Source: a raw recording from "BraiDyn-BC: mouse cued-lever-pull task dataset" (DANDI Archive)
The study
25 water-restricted, head-fixed mice were imaged across the dorsal cortex over 15 sessions while learning to pull a lever with the right forelimb within 1 s of a tone and hold it for water. The collection was made to relate cortex-wide activity to movement and to behavioural change during learning.

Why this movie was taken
It is one excerpt of many, not chosen for its content, from training day 10 of male VGluT1-Cre::Ai162 mouse VG1-GC#124, 115 days old and awake. GCaMP6s in excitatory neurons reports population calcium, not single cells, through intact skull. Left panel: blue-excited fluorescence. Right panel: blue minus violet dF/F (brighter = more active; -6.7% to +18.9%) against each pixel's 25th percentile in this clip; some blood-flow signal remains on vessels. Olfactory bulbs top, visual cortex bottom, left hemisphere left. Each frame averages 9 raw frames (about 0.3 s), blurring faster events; 0-59.4 s; scale not recorded. Tones: 3.8, 26.2, 50.4 s (pull too short); 9.7, 41.7, 46.1 s (missed); 54.4 s (successful; water 55.4 s). Pulling bouts: 0.6, 4.3-5.7, 14.0-22.5, 27.2-38.1, 51.0, 55.2-57.0 s. Licks: intermittent, 4.4-57.0 s.

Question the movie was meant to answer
Does activity across the dorsal cortex change around tones, lever pulls, licking, water and body movement, and if so where and when?

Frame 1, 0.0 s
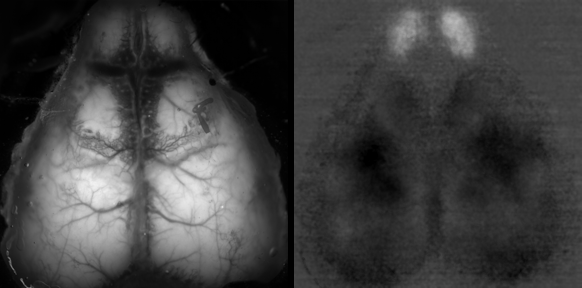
The excitatory neurons of this awake mouse's dorsal cortex are mostly quiet just before the first lever pull, while both olfactory bulbs are active. VGluT1-Cre drives GCaMP6s in glutamatergic cells: pyramidal neurons in the cortex and, probably, mitral and tufted cells in the bulbs. When they fire, calcium enters and the indicator brightens, so each patch sums the cell bodies and neuropil of many neurons. GCaMP6s decays over roughly a second, so the signal outlasts the spikes. The raw fluorescence shows both hemispheres flanking the midline sinus, with surface vessels absorbing light.

In mice generally, frontal motor areas help plan and drive forelimb and tongue movements, somatosensory cortex receives touch and limb feedback, and retrosplenial and visual areas lie behind. The task asks how these areas engage as a thirsty animal links tone, pull and water.

Now the dF/F is high in both bulbs, perhaps from sniffing or odour, though slow blood-flow residue could contribute. Central sensorimotor cortex sits below its own 25th-percentile level on both sides, darkest in the left hemisphere, contralateral to the pulling limb. Posterior cortex is nearer baseline. This probably reflects a lull between movements, but one frame cannot show whether activity is falling or about to rise.

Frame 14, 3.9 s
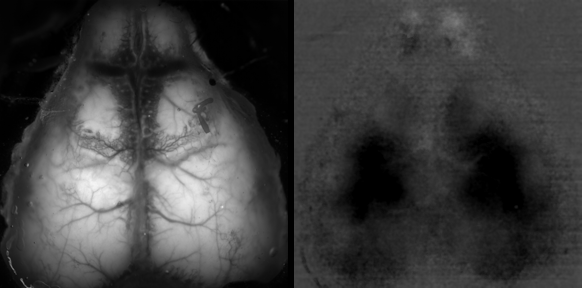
The excitatory neurons of sensorimotor cortex are in another deep bilateral trough as the tone begins at 3.8 s, so this frame shows no cortical tone response yet; calcium may need longer to build up, and the pull starts only at 4.3 s. Around the brief 0.6 s pull, the same territory rose close to baseline in both hemispheres, and by 0.9 s a left posterolateral patch, probably lateral visual or neighbouring association cortex, had brightened by about 5%. By 1.8 s sensorimotor signal had dropped sharply; it partly recovered by 3.0 s, then fell again. Such swings probably reflect widely synchronized excitation and pausing tied to movement or arousal, though imperfect blood-flow correction could deepen them.

A medial frontal patch became active at 2.7–3.3 s, peaking near 3.0 s and stronger on the left, so the lull is regional. The bulbs peaked near 1 s, sank below baseline by 2.1 s, then rebounded from 3.0 s, strongest on the right, perhaps with changing sniffing. The earlier left-sided emphasis was transient: the right trough was broader at 1.8 s, so it need not relate to the pulling limb.

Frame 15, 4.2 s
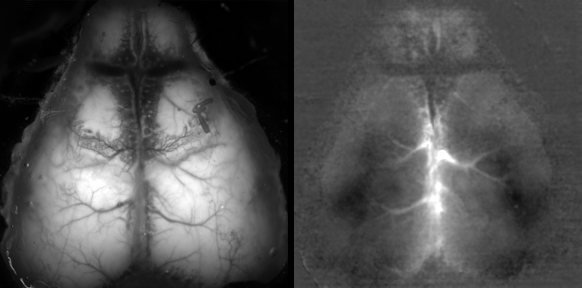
The cortex's large veins change state abruptly after the tone and around the start of the pull, while the excitatory neurons' bilateral trough largely lifts. Within about 0.3 s, the sagittal sinus and the veins draining into it become the strongest signal, tracing vessels rather than cortical areas. This is blood, not calcium: vessels carry no GCaMP. The veins also become about 20% less dark in the raw fluorescence, so they absorb less light, as expected if blood has left them. In other mice the large draining veins lose blood, apparently by constricting, at the start of locomotion (PMC11931294). My guess is therefore that bracing or another abrupt movement raised pressure and emptied the veins. The frame averages about 0.3 s and can include the pull at 4.3 s and the lick at 4.4 s, so neither can be excluded as the trigger.

Sensorimotor cortex returns close to baseline on both sides, leaving its posterolateral margins low, while frontal and lateral cortex rise slightly. Some of this may be neurons recruited by the tone or by preparation to move, but a shared blood-flow or motion shift could contribute. The diffuse glow beside the midline is therefore weak evidence for retrosplenial activation.

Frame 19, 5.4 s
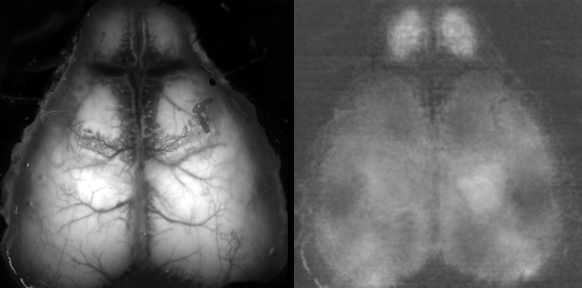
Excitatory neurons across much of the dorsal cortex become more active during the pull (4.3–5.7 s), most clearly in a patch of right parietal cortex. That patch, probably trunk/hindlimb somatosensory or neighbouring association cortex, emerges at 4.5 s and strengthens through 5.1 s; its left counterpart rises only weakly. It is ipsilateral to the pulling limb, so bracing or trunk and left-leg movement is a better guess than forelimb feedback alone. Lateral sensorimotor and posterior visual cortex also rise on both sides, while medial frontal areas and posterolateral patches lag. Tone, pulling and licking (from 4.4 s) overlap, so their contributions cannot be separated.

The venous signal weakens, persists to 5.1 s, then almost vanishes by 5.4 s, taking the midline glow with it. This step-like end favours brain movement or pressure change over retrosplenial firing; the parietal patch outlasts it, supporting a neural source. The bulbs begin brightening at 5.1 s and jump by 5.4 s, perhaps with renewed sniffing, though the same shift may contribute.

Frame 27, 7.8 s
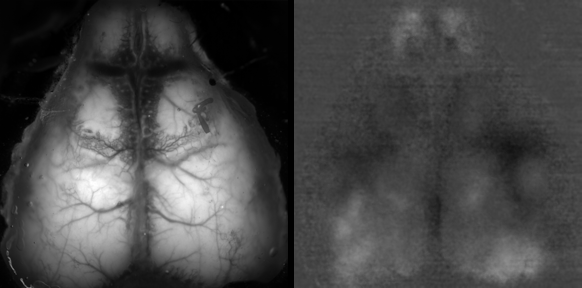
The cortex's excitatory neurons quiet from front to back after the failed pull ends at 5.7 s. Frontal and lateral sensorimotor areas drop by 6.3 s, whereas the parietal patches stay active through 6.6 s, fading mostly by 7.5 s. The left patch, weak at 5.4 s, becomes distinct by 6.3 s. This later bilateral pattern weakens a purely left-leg explanation and fits postural adjustment of trunk and both hindlimbs better. The load sensor supports some body movement, averaging about twice the session mean at 4–6 s but only 0.6 at 6–8 s, though it does not identify the body part. GCaMP6s decay alone could prolong the right patch, but the left one's late emergence suggests firing continued around the pull's end.

By 7.8 s activity remains mainly in posterior visual and posterolateral cortex on both sides, perhaps reflecting arousal or visual input, while lateral sensorimotor cortex sinks into a new trough, deepest on the right. Reduced firing probably contributes, but delayed blood inflow may deepen it; the posterior sinus also darkens. The bulbs peak near 5.7 s and fade, left first, perhaps as sniffing subsides.

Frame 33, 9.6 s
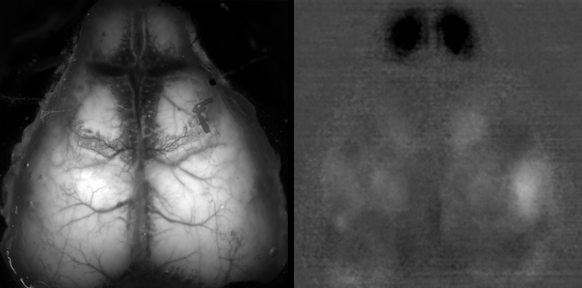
Excitatory neurons shift their activity from visual to lateral somatosensory and frontal cortex, with no lever pull or licking under way and little body movement. A right lateral patch, probably whisker (barrel) cortex, builds from 8.1 s and is still climbing at 9.6 s, near 8%; a weaker, more diffuse left counterpart peaks near 9.0 s and then fades. Paramedian frontal cortex rises alongside, more strongly on the right. In other mouse studies, whisking co-activates barrel and whisker motor cortex, so my guess is whisking or whisker contact, mainly on the left, though the whiskers are not shown. The rise begins well before the 9.7 s tone, so the tone cannot have started it.

Posterior visual activity drops by 8.4 s, sinks below baseline by 9.3 s, then largely recovers by 9.6 s. The lateral sensorimotor trough fills in meanwhile. Both bulbs fall from 8.4 s and plunge by 9.0 s, possibly because sniffing or odour drive weakened; incompletely corrected blood volume could deepen this fall.

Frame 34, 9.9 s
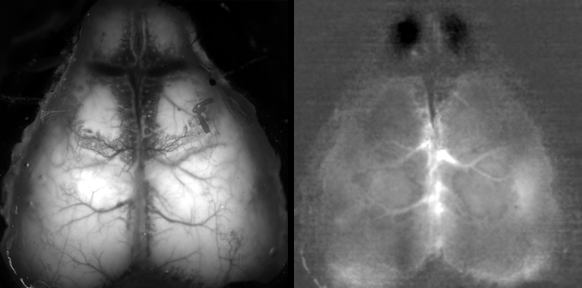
The second tone, at 9.7 s, is followed within one frame by the same vascular pattern as the first: the sagittal sinus and its draining veins light up abruptly, with the strongest signal where they meet the midline. The mouse makes no pull or lick this time, so neither is needed for the venous change. The shared factor is the tone, which could trigger a startle-like movement or pressure change that empties the veins. The veins again become about 20% less dark in the raw fluorescence, while the area outside the brain changes by only about 0.1%, which argues against stray light from the cue.

Excitatory neurons of right barrel cortex remain active, but their patch stands out less, and the right frontal patch has largely merged into its surroundings because activity has risen around them. Posterior visual cortex brightens on both sides, and the bulbs partly recover, more on the right. Because this shared step lifts the whole cortex, neither rise is secure evidence of a neural tone response.

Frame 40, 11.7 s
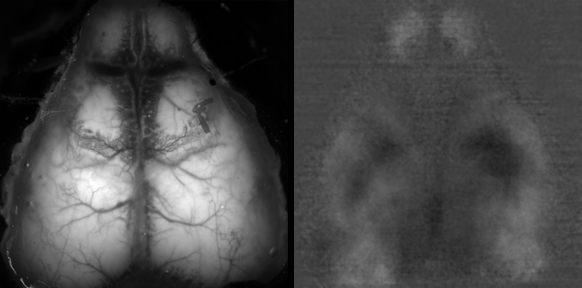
Excitatory neurons in parietal and visual cortex, and more diffusely in lateral somatosensory cortex, stay active on both sides after the missed tone. They are strongest around 10.2–10.5 s and then quiet from the midline and frontal areas outward. The venous pattern has vanished by 10.5 s while this activity remains, so at least part of it is probably neural. The parietal patches return without a pull, and the load sensor averages only 0.8 of the session mean at 10–12 s, which weakens my earlier tie to pull-related posture. A tone-triggered orienting or arousal response fits better, though a brief movement could be lost in that average. The abrupt vessel offset again favours a passing pressure change or movement over ordinary vasodilation.

By 11.7 s sensorimotor cortex is in another bilateral trough, broader and deeper on the right, while posterolateral visual cortex stays slightly active. As after the failed pull, reduced firing and delayed blood inflow may both contribute. The bulbs climb from their trough past baseline, peak at 11.1 s and then fade, perhaps reflecting a bout of sniffing after the tone.

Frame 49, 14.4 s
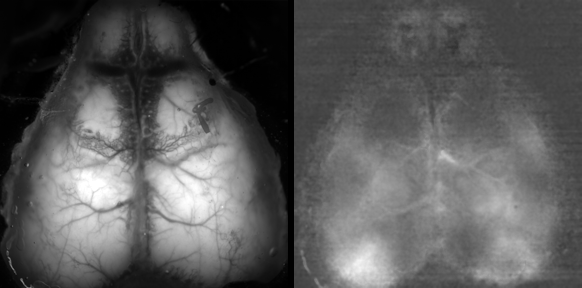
Excitatory neurons across the dorsal cortex become active before and into a pull that no tone prompted (from 14.0 s). The sensorimotor trough is deepest on the right at 12.0–12.6 s. Paramedian frontal and parietal patches rise by 12.6 s, the trough then fills in, and by 13.5 s activity is widespread. This rise before the pull could reflect arousal, preparation, or body movement starting before the lever moves; the load average jumps from 0.3 of the session mean at 12–14 s to 3.2 at 14–16 s. Left visual cortex brightens sharply at 13.5 s and stays strongest; the right, which had dipped at 12.6–13.2 s, follows more weakly. Visual input from the right field is one guess. Frontal cortex slips back by 14.4 s, so the pull brings no focal left forelimb-motor peak here.

The veins emerge faintly by 13.5–13.8 s and stand out by 14.4 s, as body movement increases. A tone is therefore not required for the venous signal, which favours a movement-linked pressure change. The bulbs plunge at 12.6–13.2 s, then recover, possibly with renewed sniffing.

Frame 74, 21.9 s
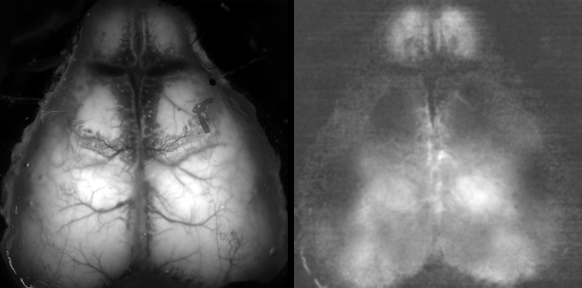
Excitatory neurons of parietal cortex stay active on both sides throughout this long, untoned pulling bout (14.0–22.5 s), while frontal cortex remains comparatively quiet. Paired patches, probably hindlimb and trunk somatosensory cortex with neighbouring association areas, become distinct by 16.5 s, persist at 18.0 s, weaken at 18.9–19.2 s and recover by 20.1 s; the right one is clearly stronger at 21.9 s. Persistence far beyond GCaMP6s decay implies repeated firing. The load sensor reads 2.6–4.2 times the session average over 14–22 s, so postural and body movement is a likely drive. No left forelimb-motor focus dominates.

Visual cortex follows a different course: its activity fades by 18.0–19.2 s, then returns on both sides, perhaps with arousal. Lateral sensorimotor cortex sinks by 19.5 s, especially on the left. The bulbs brighten right first, dim, then strengthen together from 20.1 s, possibly with sniffing.

The venous signal lasts through the bout, dipping at 18.9 s and peaking near 20.7–21.3 s. The veins are also less dark in the raw fluorescence, more so than neighbouring tissue, so maintained pressure that keeps them emptier fits better than a brief startle or vasodilation, which would add blood.

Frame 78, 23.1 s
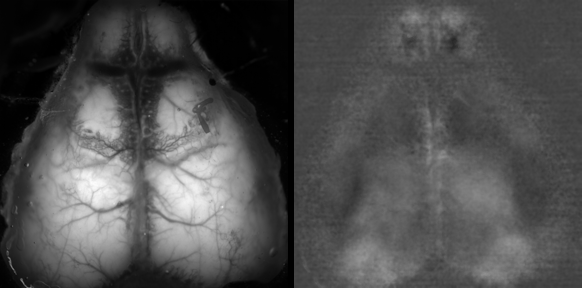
Excitatory neurons of parietal cortex stand down as the long pulling bout ends at 22.5 s. Both patches are already dimming by 22.2 s and keep fading smoothly, leaving only a faint right-sided remnant at 23.1 s. Because GCaMP6s takes about a second to decay, firing probably dropped around or slightly before the lever's release, which supports a link to effort or posture during the bout. Posterolateral visual cortex dims less and is now the most active cortical region on both sides, as after the first failed pull. Frontal cortex stays quiet, with no obvious release response.

The bulbs hold until 22.2 s, then fall quickly. Their centres dip below baseline by 23.1 s, more on the right, perhaps because sniffing drive weakened, although residual blood volume could deepen the dip.

The venous signal outlasts the pull and fades gradually rather than switching off, so relaxing pressure or blood volume fits this episode better than an abrupt brain shift.

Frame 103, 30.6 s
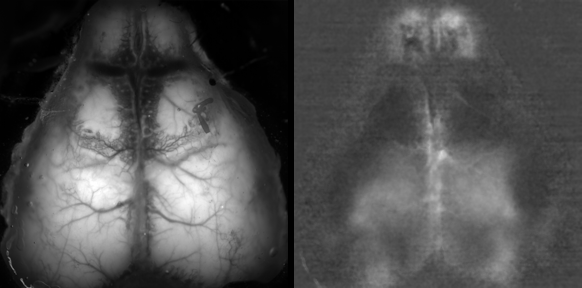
Excitatory neurons swing between two cortical states, switching from a frontal–lateral pattern before the tone to a parietal one during the new pull. By 25.5 s, paired frontal and lateral patches, probably whisker motor and barrel cortex, stand out while visual cortex falls below baseline and the bulbs are deeply depressed. This resembles the 9.0–9.3 s combination, but bilaterally and again without licking, suggesting a recurring state, perhaps whisking with altered sniffing.

Medial posterior cortex, probably retrosplenial, begins to rise at 25.8–26.1 s. By 27.0 s, after the 26.2 s tone but before the pull at 27.2 s, activity is widespread and strongest laterally, so lever pulling cannot have started it. Licks at 26.5–26.8 s overlap this rise, so tone response, licking, preparation and arousal remain possible. During the pull, frontal cortex quiets and parietal patches emerge, left-weighted at 28.2 s and clear on both sides by 30.6 s, while the load sensor reads two to three times the session average. Visual activity peaks near 28.2 s, then fades; the bulbs rebound strongly and then weaken.

The venous signal steps up right after the tone, before the pull, nearly disappears by 28.5–28.8 s, then returns during it, so it does not simply track pulling.

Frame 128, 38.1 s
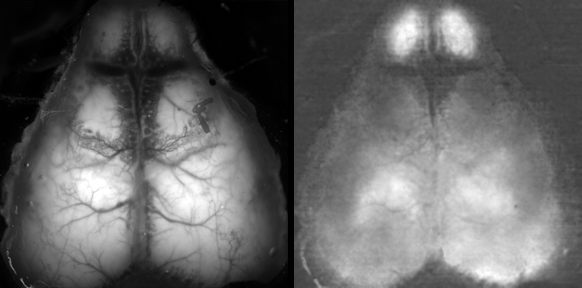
Excitatory neurons of parietal cortex keep firing on both sides through the rest of this long pull, then most of the dorsal cortex joins them as it ends at 38.1 s. The parietal patches strengthen by 31.8 s, favour the right at 33.0–34.2 s, weaken slightly and persist, while frontal cortex stays mostly low. The load sensor stays at 2.2–3.0 times the session average through this stretch, so seconds of renewed activity again fit ongoing postural or limb feedback.

By 38.1 s the left patch has become compact and strong, visual cortex brightens sharply, most on the right, and frontal and lateral areas rise. Arousal or a change of movement around release is my guess, though a shared blood or motion shift may add to it. The parietal patches are still strong here, so the earlier dimming before release is not a fixed rule.

The venous signal persists to 37.5 s, then is nearly gone by 38.1 s, which suggests pressure or blood volume changed near release. The bulbs surge at 33.0 s, dip at 34.2 s while parietal cortex is strong, then climb to their highest level by 37.8 s, so they probably follow a separate drive such as sniffing.

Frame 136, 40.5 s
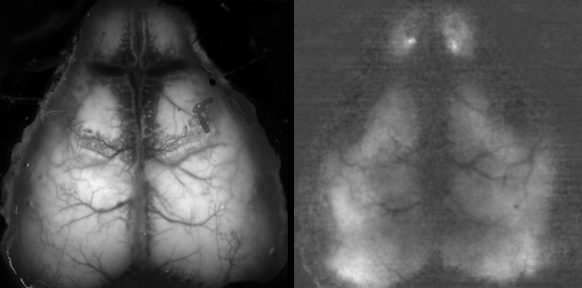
Excitatory neurons of lateral cortex become strongly active on both sides as the parietal state ends, without a tone or pull but with continued movement and then licking. The parietal patches dim by 39.0 s, hold at about 10% through 39.6 s and fall to under 5% by 40.5 s, too slowly for GCaMP6s decay alone, so some firing probably continued after release. Lateral cortex leads on the right until 39.0 s; a left lateral patch, probably barrel cortex, then overtakes it and peaks at 39.6–39.9 s, with a band reaching into left frontal cortex. Licks at 39.4–40.0 s overlap the peak, and the load sensor reads 2.7 times the session average at 38–40 s, so orofacial movement is a candidate alongside whisking or contact on the right. The rise starts before the first lick, so licking cannot explain all of it. Visual cortex is active too, so this is not the earlier frontal–lateral pattern repeated. It wanes by 40.2–40.5 s, leaving posterolateral visual cortex prominent.

The left bulb collapses by 39.0 s and dips below baseline while the right stays strong until 39.9 s. Sniffing alone should drive both, so unequal nostril airflow or odour input is more likely. Small foci then appear in both bulbs, possibly local glomerular input.

The draining veins now appear dark against active cortex, opposite to their state during pulling, so blood volume or pressure has probably shifted.

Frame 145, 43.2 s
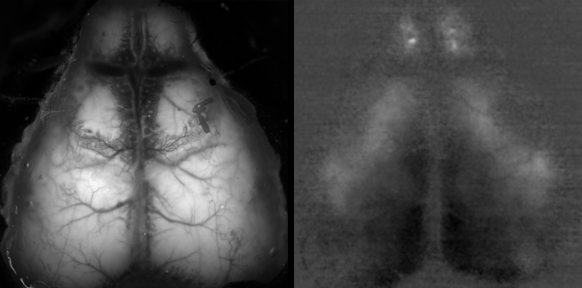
Excitatory neurons of posterior cortex fall quiet on both sides while frontal and lateral somatosensory cortex stay active, so the missed tone at 41.7 s arrives while the mouse is licking (40.8–42.5 s). In other mice, focal frontal activity supports licking (PMC8285666), so tongue and jaw control could sustain this anterolateral band, which probably includes mouth as well as whisker areas. It outlasts the last lick, so licking need not explain all of it. Visual activity is already fading at 40.8 s and near baseline by 41.4 s, so the tone did not start the decline. Visual, parietal and retrosplenial cortex then sink below baseline, deepest beside the posterior midline by 43.2 s; delayed blood inflow after the earlier activity could deepen this.

The frontal bands brighten at 42.0 s, just after the tone, and hold near 4% to 43.2 s, but the parietal patches do not return. Parietal activation is therefore not a fixed response to missed tones; the animal's state may decide it.

The sinus flashes at 42.0 s and largely subsides by 42.3 s, again favouring a brief movement or pressure change. Its later prominence is mostly contrast with depressed cortex.

The small bulb foci persist while the surrounding bulb signal dips, left more than right, and partly recovers. This supports a local source, possibly glomeruli, with changing sniffing around it.

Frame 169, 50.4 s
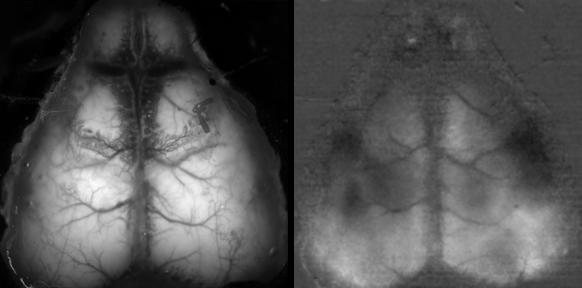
Excitatory neurons pass through a cortex-wide rise and trough, then enter a combination that neither earlier state describes, so my two-state account was too simple. The frontal and lateral bands weaken at 44.4 s while the mouse licks (43.9–44.9 s), then peak at 45.0–45.3 s, just after its last contact and before the missed tone at 46.1 s, so they do not follow licking closely. By 46.8 s they are fading, especially on the right, and the parietal patches again stay absent. Activity is widespread at 48.0 s, with licks at 47.7–48.0 s, but by 49.2 s nearly the whole cortex is below baseline. Synchronized pausing, perhaps with lower arousal, is my guess, and delayed blood inflow may deepen it.

Lateral sensorimotor cortex sinks further at 49.8–50.1 s while medial frontal and retrosplenial cortex rise. By 50.4 s visual cortex is also strongly active and parietal cortex lags. The rise begins before the 50.4 s tone, so the tone cannot have started it; arousal or preparation for the licks (from 50.3 s) and the 51.0 s pull is likelier.

The 46.1 s tone brings no abrupt venous step, whereas small flashes accompany licking near 43.8 and 44.7 s, so movement matters more than the tone itself. The bulbs brighten at 46.8 s, then sink, though a small left focus persists.

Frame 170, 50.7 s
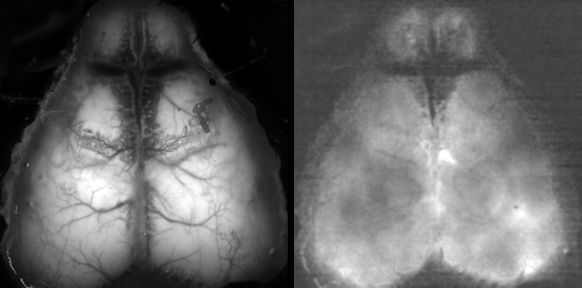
The dorsal cortex's veins flip state just after the 50.4 s tone and before the 51.0 s pull. Within one frame, the dark draining veins disappear into their surroundings or brighten, the posterior sinus lights up, and an intense spot marks where a right-hand vein meets the midline. The step again follows a tone closely, but licks at 50.3–50.8 s overlap it. A startle, bracing or licking movement that raises pressure and empties the veins is my guess; the lever pull cannot yet be the cause.

Excitatory neurons of visual cortex remain active, with the strongest focus now in right posterolateral cortex. The bilateral depression of lateral sensorimotor cortex largely fills in, and both bulbs jump from near or below baseline. Because the step lifts nearly everything at once, and GCaMP6s rises more slowly, these gains are weak evidence for tone-evoked firing. Parietal cortex still lags, especially on the left, so the patches seen during longer pulls have not formed.

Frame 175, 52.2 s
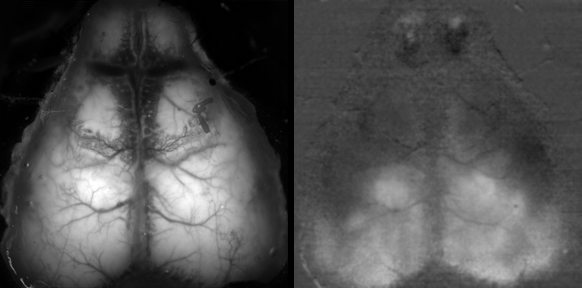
Excitatory neurons of parietal cortex join in around the brief 51.0 s pull and outlast the cortex-wide rise. The left patch emerges faintly at 51.0 s and is distinct by 51.6 s. On the right, activity seems to extend from the posterolateral focus toward the midline, leaving a parietal patch by 51.9 s. A long pull is therefore not required. Limb or trunk feedback is plausible, since the load sensor averages 1.5 times the session mean at 50–52 s, but the preceding tone and licking remain alternatives.

The sinus signal peaks at 51.0 s and is gone by 51.6 s, when parietal and visual cortex remain active, supporting a neural source there. Frontal and lateral cortex then fall sharply by 51.9 s, with far-lateral cortex on the right sinking into a trough. So fast a drop outpaces typical GCaMP6s decay, so blood or motion probably contributes alongside reduced firing.

The bulbs stay strong until 51.6 s, then collapse together, the right dipping below baseline by 52.2 s and the left ending near it, except for small anterior foci, perhaps because sniffing drive weakened.

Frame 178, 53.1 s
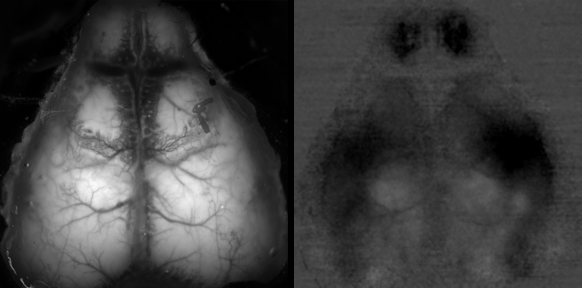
Excitatory neurons of posterior cortex wind down after the failed trial, with no tone, pull or licking under way and the mouse nearly still: the load sensor averages only 0.1 of the session mean at 52–54 s. Parietal and visual activity fades smoothly over about a second, roughly as expected if firing has largely stopped and GCaMP6s is decaying. The visual areas are nearly at or just below baseline by 53.1 s, while both parietal patches and a small right posterolateral focus remain faintly active.

Lateral sensorimotor cortex sinks further on both sides, broadest and deepest on the right; low signal also extends along the posterolateral margins. A similar right-weighted trough followed the first failed pull and the 9.7 s missed tone, each time about two seconds after widespread activation. That repeated lag fits delayed blood inflow, imperfectly corrected, added to reduced firing, and the sudden stillness gives a reason for firing to fall. Suppression of these neurons is therefore not established.

The bulbs fall well below baseline, right first, and their small anterior foci disappear by 53.1 s, so that local drive has probably weakened too.

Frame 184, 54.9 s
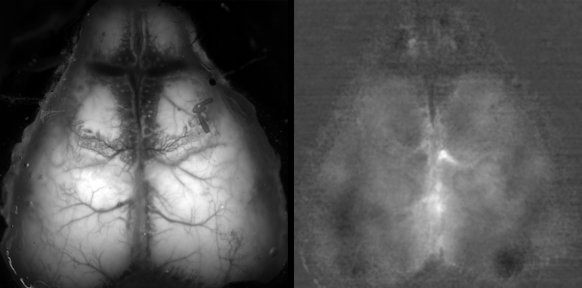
Excitatory neurons reach a cortex-wide low just before the 54.4 s tone, then much of the dorsal cortex recovers before the successful pull at 55.2 s. The parietal patches are gone by 53.7 s. The trough spreads from right lateral sensorimotor cortex to its left counterpart and posterolateral visual cortex, leaving only medial posterior cortex relatively spared by 54.3 s. Quiet cortex therefore did not prevent this success.

By 54.6 s the sinus and draining veins light up, the sixth such step close to a tone, again favouring startle, bracing or pressure change. Frontal and lateral cortex brighten most by 54.9 s, one frame after the veins appear. That delay suits slowly rising GCaMP6s in neurons recruited by the tone or by preparation to pull, but licks begin at 54.6 s and may contribute, and the vascular signal is still growing. Neither the pull nor the 55.4 s water can be the cause.

A right posterolateral visual patch stays low. The bulbs return near baseline, and a small left focus stands out again, possibly glomerular input.

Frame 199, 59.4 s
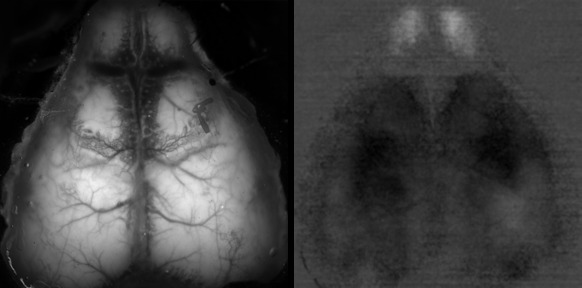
Excitatory neurons are broadly active during the successful pull and water delivery, then activity narrows to parietal cortex and moves backward. At 55.8 s frontal-lateral, parietal and visual cortex are all active on both sides, without a dominant left forelimb focus. Frontal and parietal areas were already raised at 55.2 s, before the 55.4 s water, so water did not start this. Pulling, licking (to 57.0 s) and water overlap, so none can be singled out for what follows. The venous signal is gone by 56.4 s, while pulling continues and the parietal patches persist, right stronger, through 57.0 s, supporting a neural source there.

After release the left patch fades steadily while the right weakens and briefly revives, and posterolateral visual cortex brightens on both sides, peaking at 58.5 s, possibly with arousal or visual input. By 59.4 s nearly the whole cortex falls, deepest in lateral sensorimotor areas. Visual cortex drops faster than GCaMP6s decay readily explains, so blood or motion probably contributes. Failed pulls showed a similar parietal-to-posterior-to-trough sequence, so nothing here is clearly reward-specific.

The bulbs surge by 56.4 s, peak near 57.3 s and stay strong to 58.8 s, then weaken, perhaps with sniffing around the water.

